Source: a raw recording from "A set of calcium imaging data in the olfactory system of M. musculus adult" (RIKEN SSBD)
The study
Two-photon GCaMP imaging in living adult mice, from sensory neurons to mitral/tufted cells of the olfactory bulb, comparing activity under different nasal airflows and during odors at several dilutions.

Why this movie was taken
It is one of a series on mixtures of ethyl hexanoate and benzaldehyde under periodic or continuous airflow. Here the label reads 'EHXbz' 1:10000 (proportions unknown), with periodic airflow, one artificial sniff per 0.6 s (inferred). Mitral/tufted cells, probably dendrites in glomeruli (inferred), carry GCaMP (brighter when calcium rises). Both panels show the same 509 x 24 µm strip, 0.66 µm per pixel. Top: fluorescence, gray. Bottom: dF/F against the mean of 41-46 s, blurred: black no change, red +30%, yellow +80%, white +150% or more, blue -25%, cyan -50%. 188 frames, 0.106 s apart, each the mean of 3 scans, cover 41.0-60.8 s of a 315 s recording. Stimulus times are not recorded; the first of six odor presentations is put at about 48 s from sampled trials of the series. Motion and bleaching are not corrected. The recording was not chosen for what it shows and may be uneventful.

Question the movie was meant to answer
Does calcium in the strip change around the expected odor time or with the sniff rhythm, and if so where, when and in which direction?

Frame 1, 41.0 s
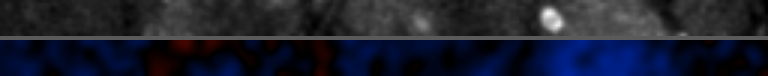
The strip probably cuts through several glomeruli of the olfactory bulb, where mitral and tufted cells spread their apical dendrites. Sensory neurons expressing the same odorant receptor converge on a glomerulus and release glutamate there. This depolarizes the dendrites, and calcium enters through NMDA receptors and voltage-gated channels, brightening GCaMP. Periglomerular and short-axon cells restrain this drive, so an odor can excite one glomerulus and suppress another. Airflow matters too: it delivers odor in pulses, and many sensory neurons also respond to mechanical pressure, so each artificial sniff may pace calcium even in clean air. The experiment will test whether an ethyl hexanoate and benzaldehyde mixture adds a response to that rhythm.

At this moment, about 7 s before the expected odor, the tissue appears to be at rest or between sniff-driven rises. Broad, dim patches of neuropil, some about 80 µm across and so glomerulus-sized, are separated by darker gaps. A bright oval about 15 µm wide beside one patch is probably a tufted or other juxtaglomerular cell body. That neighboring patch sits roughly a tenth below its 41–46 s mean, while the rest stays near baseline. It may be in a trough of fluctuating activity, although tissue movement or drift could also contribute, and a single frame cannot show a rhythm.

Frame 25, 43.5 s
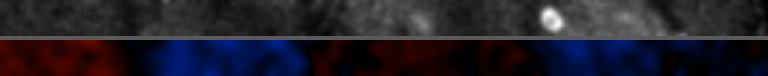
Before the expected odor, the glomeruli are already active, and calcium in each patch of mitral/tufted dendrites rises and falls within a few tenths of a second. The patch beside the bright cell body swings from about 18% below its mean at 42.3 s to about 20% above it at 43.2 s and back, in regular cycles of about 0.6 s, so sniff pacing is likely. The cell body brightens and dims with that patch, so it may belong to the same glomerulus.

The patches do not rise together. At 42.3 s the far-end and middle patches are high while the others are low; at 43.1 s this largely reverses. Each change fills a whole patch and the cell body stays in place, so sideways movement is unlikely, although depth movement is not excluded. In other work, sensory input is locked to the sniff in most glomeruli (PMC7378796), and about half respond to airflow itself, to differing degrees (PMC13116878); receptor-neuron mechanosensitivity and local inhibition probably contribute here. My earlier suggestion of resting tissue now looks wrong: that dim patch was probably in a trough.

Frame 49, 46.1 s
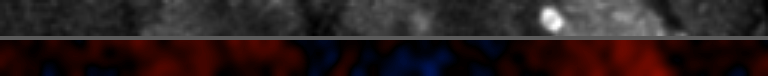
The glomeruli keep cycling before the expected odor, each with its own timing. The mitral/tufted dendrites beside the bright cell body reach calcium highs at 44.4, 45.0 and 46.1 s, with a weaker one near 45.5 s, and sink to about 15–18% below their mean at 44.7, 45.2 and 45.9 s. This is one regular rise and fall every 0.6 s, which strengthens the case for sniff pacing. The cell body follows.

The second patch from the far end cycles almost exactly in step with this one, while the middle patch does roughly the opposite, low at 44.4 s and slightly high at 45.2 s. Its sensory input could come earlier or later in each sniff, and without recorded sniff times a lead cannot be told from a longer delay. Opposite changes argue against a uniform depth shift, but sniff-locked tilting remains possible.

The far-end patch falls with the two in-step patches at 45.2 s, so my earlier pairing of it with the middle patch does not hold consistently. No lasting shift appears.

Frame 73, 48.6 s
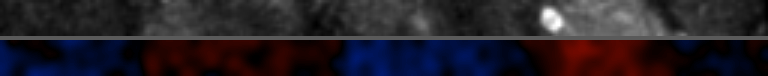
The glomeruli keep cycling with the sniffs, and no odor response stands out by 48.6 s, just past the expected onset. The mitral/tufted dendrites beside the bright cell body fall steeply after 46.1 s to about 17% below their mean, then keep a high every 0.6 s, including 47.4, 48.0 and 48.6 s, with lows between. The last is no larger than those before. The cell body and the second patch from the far end follow, while the middle patch remains roughly opposite. In a companion recording of this strip under continuous airflow the 0.6 s cycle is missing, which supports pacing by the sniffs.

The far-end patch shows its own timing: it is high at 46.5 and 47.8 s, and over all cycles so far it peaks about 0.14 s before the patch beside the cell body. That lead explains why it seemed to switch partners earlier. Its sensory neurons may fire earlier in each sniff, or inhibition may delay the others. The mixture may not have arrived yet, or any early effect is lost within the rhythm.

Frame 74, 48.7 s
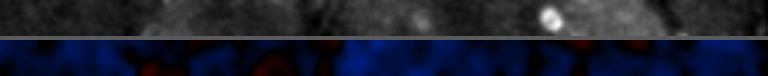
The mitral/tufted dendrites beside the bright cell body leave their sniff-driven high, falling in about 0.1 s from roughly 10% above their mean to slightly below it. The cell body dims slightly, and the second patch from the far end also sinks to near its mean. This fits the established cycle, in which 48.7 s lies between the high and the trough. Glutamate release has probably waned, letting calcium be cleared, perhaps helped by local inhibition. The drop is quick for GCaMP, so slight depth movement may contribute.

The middle patch has not risen as its partners fall: it crested at 48.3 s, about 0.2–0.3 s before them, and is still 8% below its mean, as the far-end patch is by 5%. Its "opposite" rhythm is therefore better read as a shift in phase, most simply an earlier drive in each sniff, than as a strict mirror image, which weakens the idea of simple seesaw tilting or direct reciprocal inhibition. No glomerulus shows an added rise or lasting suppression, so there is still no sign of the mixture.

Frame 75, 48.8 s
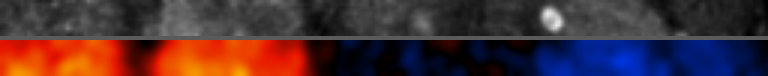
The first likely odor response has begun. Within about 0.1 s, mitral/tufted dendrites in the far-end glomerulus and its neighbor switch from near or below their mean to roughly 40% above it, three to four times their usual sniff-driven highs of about 10%. The far-end glomerulus was probably due to rise in its cycle, but the second was heading for its trough, so sniff pacing alone does not explain the jump.

Sensory neurons whose receptors bind a component of the mixture have probably fired a synchronized volley, releasing glutamate onto both glomeruli. The rise fills each glomerulus while the gap between them rises far less, and the bright cell body stays in place, which argues against movement.

The middle glomerulus remains near its mean, so activation is selective. The dendrites beside the cell body fall about 15% below theirs, no deeper than earlier troughs, so lateral inhibition is not yet shown. Later sniffs must confirm the response.

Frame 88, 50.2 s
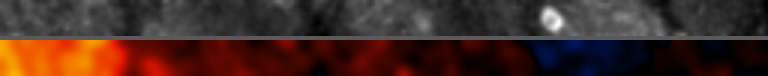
The mixture has probably excited some glomeruli while suppressing another, and it acts in two volleys. Calcium in far-end mitral/tufted dendrites reaches at least 150% above its mean by 49.0 s and in the second glomerulus doubles. The second then halves its rise by 49.4 s, to about 50%, and doubles again at 49.6–49.7 s; the far-end one dips only slightly at 49.4 s, its peaks beyond the display range. Two successive odor-laden sniffs or odor pulses about 0.6 s apart would produce this. By 50.2 s they have fallen to about 50% and 10%, so glutamate input has probably waned.

The middle glomerulus joins about 0.2–0.3 s late and more weakly, reaching roughly 40% at 49.3 s and 20% at 50.1 s, so its earlier silence was a delay. Weaker or later receptor drive is likely.

The dendrites beside the cell body miss the sniff highs expected near 49.2 and 49.8 s and sink to roughly 25–30% below their mean, lowest at 50.0 s, then recover almost fully by 50.2 s. The cell body dims and recovers too. Periglomerular or short-axon inhibition is a good candidate, although reduced sensory input remains possible. The patch beyond keeps fluctuating near its mean, arguing against general dimming.

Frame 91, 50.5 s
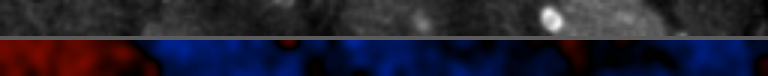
The odor response is ending, and the suppressed glomerulus rejoins the sniff rhythm. Calcium in the far-end mitral/tufted dendrites drops steadily from about 50% above its mean to about 10% by 50.5 s. Sensory neurons have probably stopped releasing glutamate, leaving calcium to be cleared.

The dendrites beside the cell body rise from just below their mean to roughly 10% above it at 50.3–50.4 s, then return near it. This equals their pre-odor high and falls where the 0.6 s cycle predicts, supporting a brief suppression that masked the sniff drive without resetting its timing, perhaps by local inhibition.

The second glomerulus, formerly in step with this one, instead decays straight through its mean to about 8% below it, showing no high of its own when one is due. Lingering inhibition or receptor adaptation may explain this. The middle glomerulus falls similarly, but at its usual trough. By 50.5 s the patch beyond is low too, so slight depth movement may contribute.

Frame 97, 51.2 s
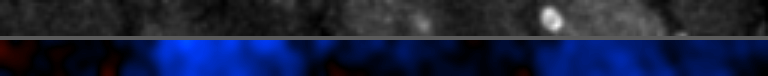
The second glomerulus from the far end passes from excitation into a suppression that lasts at least a whole sniff cycle. Calcium in its mitral/tufted dendrites stays roughly 13–17% below the mean from 50.6 to 51.2 s, with no rise at the high expected near 51.0 s. Losing both calcium and rhythm suggests weakened sensory drive, perhaps from adapted receptor neurons or GABA acting on their terminals. Lingering dendritic inhibition or potassium currents after strong firing could also contribute.

The dendrites beside the cell body cycle normally: low at 50.6 s, about 10% above their mean at 51.0 s and low again at 51.2 s. Their earlier suppression has therefore ended, and sniff airflow is still reaching the nose. The middle glomerulus resumes its small swings, slightly high at 50.7 s and low at 51.1 s, again ahead of these dendrites. Such different courses make the depth movement I raised at 50.5 s an unlikely cause.

The far-end glomerulus settles about 4% above its mean from 50.6 to 51.1 s and then reaches it, with no clear sniff peak, so its rhythm may be blunted too.

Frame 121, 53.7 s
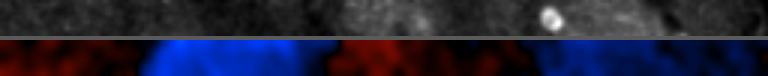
The second glomerulus from the far end remains suppressed for more than 3 s after its excitation ended, but its sniff rhythm is already returning on the lowered baseline. Calcium in its mitral/tufted dendrites sinks to its deepest point, about 22% below the mean, at 51.8 s. It then makes small swings every 0.6 s: shallower at 52.1–52.2, 52.8 and 53.3 s, the last two only 10–11% below, and back to 18–20% below at 52.4, 53.1 and 53.7 s. These fall in step with the highs of its former partner, but they are about a third of their pre-odor size.

The far-end glomerulus responded more strongly yet shows no such suppression. It rises about 10% at 52.0 s, dips at 52.4 s and rises slightly again near 53.1 s, fitting its early phase and weakening my suggestion of a blunted rhythm. Firing strength alone therefore cannot explain the suppression. Glomerulus-specific receptor adaptation or lasting inhibition are better candidates.

The dendrites beside the cell body keep their timing, high at 51.6, 52.1, 52.7 and 53.4 s and low between. The middle glomerulus reaches 13% above its mean at 51.3 s, barely rises near 51.9 and 52.5 s and reaches about 9% at 53.1 and 53.7 s, so its drive probably varies between sniffs.

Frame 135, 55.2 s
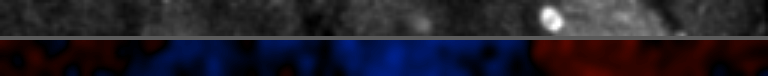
The second glomerulus from the far end is slowly recovering from its post-odor suppression, and its sniff rhythm is growing faster than its baseline is rising. Calcium in its mitral/tufted dendrites eases from about 18% below the mean at 53.7 s to 10% below at 53.9–54.0 s, sinks to 16% at 54.2 s, eases to 7% at 54.6 s, sinks again to 17% at 54.9 s and is only about 4% below at 55.2 s. The dendrites beside the cell body swing in step, high at 53.9, 54.5 and 55.2 s and low at 53.7, 54.2 and 54.9 s, so the old timing survived. This confirms the weak rhythm seen by 53.7 s.

Sniff-driven glutamate release is probably getting through again, as receptor neurons recover from adaptation or GABA's brake on their terminals fades; the movie cannot separate these.

The middle glomerulus keeps its different phase, just above its mean at 55.0 s but about 9% below at 55.2 s. The far-end one makes hardly any peak near 54.3–54.4 s, when a high was due, then rises about 7% at 55.0–55.1 s, ahead of its neighbor as before.

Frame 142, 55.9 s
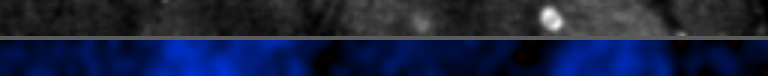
The sniff rhythm continues across the glomeruli, but the second from the far end is still suppressed. Calcium in its mitral/tufted dendrites falls to about 14% below the mean at 55.5 s, eases to roughly 8% below at 55.7–55.8 s, then sinks to about 14% below at 55.9 s. The shallow value I read at 55.2 s was therefore mostly a cycle high. The rhythm has returned, but receptor adaptation or lingering inhibition probably still holds the baseline down.

The dendrites beside the cell body are high at 55.2 and 55.7 s and about 15% low at 55.4 s, and by 55.9 s they are again 13% low and still falling. Highs 0.5–0.6 s apart fit the same cycle as before, within the spacing of the frames, so the artificial sniff is still the likely pacemaker.

Glomerular timing still differs: at 55.6 s the far-end and middle dendrites have regained their means while the second is still about 11% below, so uniform depth movement cannot explain everything.

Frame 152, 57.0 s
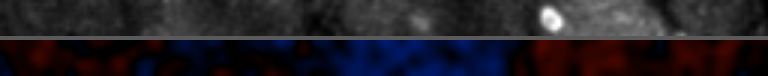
The second glomerulus from the far end is regaining sniff-driven activity, most clearly in its highs. Calcium in its mitral/tufted dendrites eases from about 18% below the mean at 56.0 s to only 2% below at 56.4 s, falls to 13% below at 56.7 s, then climbs back to its mean at 57.0 s, its highest point since the suppression began. Sensory glutamate release is probably strengthening as receptor adaptation or GABA's brake fades. Recovery is still incomplete, because its highs before the odor were about 9% above the mean, and one high does not establish a new baseline.

The middle glomerulus is high at 56.1 and 56.7 s and low at 56.5 and 57.0 s, a repeat near 0.6 s. The far-end one stays mostly above its mean, up to 9% at 56.4 s, so its peaks are less distinct here.

The dendrites beside the cell body recover from their trough slightly sooner than the second glomerulus, at 56.2 and again at 56.8 s, so the suppressed glomerulus may now lag a little.

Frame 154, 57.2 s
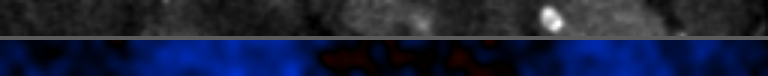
The second glomerulus from the far end falls straight back into a trough, so its high at 57.0 s was one sniff-paced peak, not a restored baseline. Calcium in its mitral/tufted dendrites drops from its mean to about 7% below at 57.1 s and 13% below at 57.2 s. The swing is approaching its pre-odor size, which suggests that sensory glutamate now comes through on some sniffs while the level around which calcium swings is still lowered, probably by weaker sensory drive or lingering inhibition.

The dendrites beside the cell body fall too, from about 5% above their mean to 12% below. The second glomerulus does not trail them, which weakens the lag I suggested at 57.0 s. The cell body falls less and slightly later, perhaps because somata clear calcium more slowly than thin dendrites.

The middle glomerulus instead recovers from about 7% below its mean to its mean, heading for the high due around 57.3 s. This opposite course argues against uniform depth movement, though local motion could steepen the fast falls.

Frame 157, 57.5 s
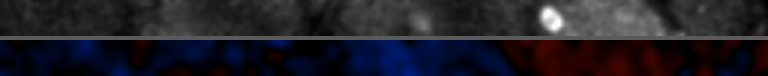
A new sniff-like volley drives the glomeruli in their usual order, and the second from the far end shares in it. The middle glomerulus peaks first, roughly 5% above its mean at 57.3 s, as its 0.6 s rhythm predicted, then falls to about 7% below by 57.5 s. Meanwhile the mitral/tufted dendrites beside the cell body reach their trough, 16% below their mean, at 57.3 s and climb to about 5% above it within about 0.2 s, as renewed sensory glutamate probably reopens calcium entry. The cell body brightens with them.

The second glomerulus rises from about 13% below its mean to only 2% below it. After 56.4 and 57.0 s this is its third such high in a row, so sniff drive is now getting through repeatedly, though the highs remain below their pre-odor level.

The far-end glomerulus stays slightly below its mean and misses the high due near 57.3 s. Its drive probably varies between sniffs, as the middle one's did, because a single missed peak is no sign of renewed suppression.

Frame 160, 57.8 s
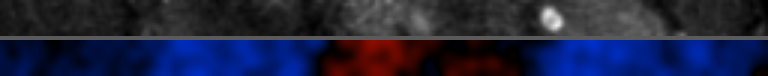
The sniff drive passes from one set of glomeruli to another, with calcium falling in the in-step pair as it rises in the middle one. The mitral/tufted dendrites beside the cell body hold their high to 57.6 s, then drop to about 15% below their mean by 57.8 s, and the cell body dims slightly less. The second glomerulus stays near its mean to 57.6 s and sinks equally deep, so sniff input still reaches it. Glutamate release has probably paused, with inhibition perhaps speeding the fall.

The middle glomerulus climbs from about 7% below its mean to roughly 10% above, close to the high due near 57.9 s. That is larger than its last peak, so its drive varies between sniffs. Its texture also changes, so slight movement may add to the swing.

The far-end glomerulus bottoms near 57.7 s and eases slightly as its neighbor is still falling, keeping its early phase despite the missed high.

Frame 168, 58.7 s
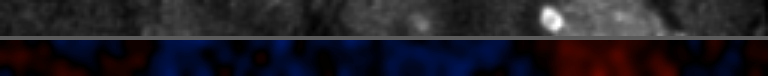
Sniff-paced activity runs through two more cycles, and the second glomerulus from the far end shares in both from a lowered baseline. The mitral/tufted dendrites beside the cell body rise from their trough at 57.8 s to about 4% above their mean at 58.2 s, return to about 18% below at 58.4–58.5 s and reach about 6% above at 58.7 s. Troughs 0.6 s apart support the inferred sniff period.

The second glomerulus reaches only 8% below its mean at 58.2 s and 3% below at 58.7 s. It is still low at 57.9 and 58.6 s, when those dendrites are already recovering, which hints again at the slight lag I doubted at 57.2 s. Weakened sensory drive or inhibition could delay its rise.

The far-end glomerulus rises early, by 57.9 and 58.6 s, and the middle one earlier still: it is high at 57.8–57.9 s, low at 58.3 s and high again at 58.5 s, as its partners reach their trough. The patch beyond the cell body rises about 14% at 58.2 s but stays near its mean at 58.7 s, so its drive varies. All patches are low at 58.4 s, so depth movement may contribute there.

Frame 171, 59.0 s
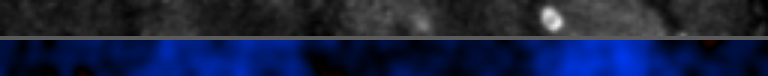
The sniff drive ends and calcium falls through the glomeruli in sequence, while the middle glomerulus moves the other way. The far-end mitral/tufted dendrites slip below their mean first, at 58.8 s, when those beside the cell body are still about 7% above theirs. The latter then drop to about 7% below by 58.9 s and 18% below by 59.0 s, close to 0.6 s after their last trough. Glutamate release has probably waned, with local inhibition perhaps speeding the fall. The cell body dims a little less.

The second glomerulus is 1% below its mean at 58.8 s, then sinks to about 13% below. Sniff input again lifts it to its mean but not to its pre-odor highs, so weakened drive or lingering inhibition still seems likely.

The patch beyond the cell body stays slightly high until 58.9 s, and the middle glomerulus recovers from about 12% below to 3% below its mean by 59.0 s, close to its expected rise. Such staggered, opposing changes argue against uniform depth movement, although local motion could steepen the fastest fall.

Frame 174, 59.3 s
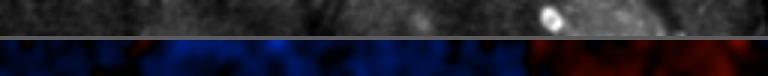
A new sniff-paced wave of calcium crosses the glomeruli, reaching the second from the far end on a still lowered baseline. The middle and far-end glomeruli crest first, at 59.1 s: the middle one reaches about 4% above its mean, fitting its 0.6 s rhythm, and sinks 6% below by 59.3 s, while the far-end one only touches its mean. The patch beyond the bright cell body rises from 59.2 s. The mitral/tufted dendrites beside that cell body climb from about 16% below their mean at 59.1 s to 4% above at 59.3 s, when their next high is due. Sensory glutamate has probably reopened calcium entry there.

The second glomerulus eases from about 12% to 6% below its mean over the same time, a smaller rise. Averaged over recent cycles it trails its former partner by only about 0.03 s, less than one frame, so the difference is mainly one of strength; weakened sensory drive or lingering inhibition could explain it. The staggered order, with some glomeruli falling as others rise, argues against uniform depth movement.

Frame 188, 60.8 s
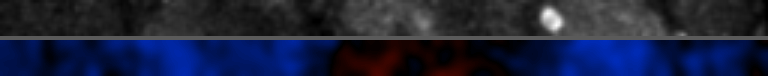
The second glomerulus from the far end regains sniff-driven highs at its mean about 10 s after its odor excitation ended, but not yet its pre-odor activity. Calcium in its mitral/tufted dendrites is still about 8% below the mean at 59.8 s, when those beside the cell body are already high. It then comes within 1% of its mean at 60.1 s and exceeds it by 3% at 60.6 s, the first value clearly above since the suppression began, yet its highs before the odor were about 9% above. Between sniffs it falls to about 15% below at 60.3 s and 12% below at 60.8 s, against about 9% before the odor, so the whole rhythm still rides on a lower level and its swing is about two thirds of the former one. The recovery so far means that bleaching alone cannot explain the long depression. Sensory drive is probably recovering from adaptation or presynaptic inhibition, perhaps with lingering inhibition.

The dendrites beside the cell body swing from about 15% below at 60.3 s to 12% above at 60.6 s, and the cell body follows. The middle glomerulus does the reverse, which argues against uniform depth movement, though the shared low at 59.5 s could include some. The sniff rhythm thus outlasts the probable odor response, with no second one visible by the end.

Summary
In each glomerulus, sensory neurons sharing one odorant receptor excite mitral/tufted dendrites with glutamate, calcium enters, and local interneurons restrain the drive. From 41 to 48.7 s, before any response, calcium rose and fell in each glomerulus every 0.6 s by about 5–15%, with glomerulus-specific timing: the middle one peaked about 0.23 s and the far-end one about 0.14 s before the dendrites beside the bright cell body. At 48.8 s the far-end glomerulus and its neighbor jumped to about 40% above their means. By 49.0 s the first reached at least 150% and the second had doubled; the second halved its rise at 49.4 s and doubled again at 49.6 s, as two volleys would produce. The middle glomerulus joined weakly, reaching 40% at 49.3 s. The dendrites beside the cell body sank to about 25–30% below their mean from 49.4 to 50.0 s, possibly through local inhibition, and rejoined the rhythm by 50.3–50.4 s. The second glomerulus then fell 13–17% below its mean from 50.6 s, reached about 22% below at 51.8 s and lost its rhythm for about two cycles. Small swings returned from about 52 s and highs at its mean from 57.0 s, but by 60.8 s the rhythm was still smaller and lower than before.

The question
The movie answers largely yes. Calcium changes near the expected odor time: it rises strongly in two glomeruli from 48.8 s, rises later and weakly in the middle one, and falls beside the cell body. The second glomerulus follows its rise with a long decrease. The onset frame at 48.8 s and those through 50.2 s show this best. A 0.6 s rhythm runs before and after in all five patches, with neighboring glomeruli moving oppositely, as at 57.5 and 60.8 s. A companion periodic-airflow recording of the same strip, labeled with the reverse mixture, shows the same rhythm, order and suppression, while two under continuous airflow lack the 0.6 s rhythm, so it is airflow-paced. However, stimulus and sniff times are unrecorded, depth movement is uncorrected, and the largest rises exceed the display range. With no single-odor or blank trial examined, neither odor identity nor mixture effects can be assigned.

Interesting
1. The second glomerulus stayed depressed for about 10 s, while the more strongly excited far-end one did not. Under continuous airflow it was excited about as strongly but averaged only 4–6% below its mean at 51–53 s, against 18% here. The depression may therefore be mostly a loss of airflow-driven calcium, through receptor adaptation or presynaptic inhibition; in other work, habituation after a much longer odor was attributed to the receptor neurons (PMC4585128). I am fairly confident of the difference, but not of the cause. Imaging receptor terminals alongside the dendrites, with and without GABA-B blockers, would help.

2. The dendrites beside the cell body missed two sniff highs, then resumed on time. Under continuous airflow their dip was about 10% or less, so the odor may mainly remove sniff-driven calcium, by inhibition or reduced input, without resetting the timing. I am confident of the suppression, less of its mechanism. Recorded airflow, terminal imaging and silencing of periglomerular or short-axon cells could test this.

3. As the second glomerulus recovered, its rhythm grew back to about two thirds of its former swing while its level stayed about 8% low, with the highs (2% below the mean on average, against 9% above before) falling shorter than the troughs. Rhythm and baseline may recover at different rates. I am moderately confident, because other patches also drift down by a few percent. Motion-corrected trials with a structural marker, including clean-air trials, could test this.

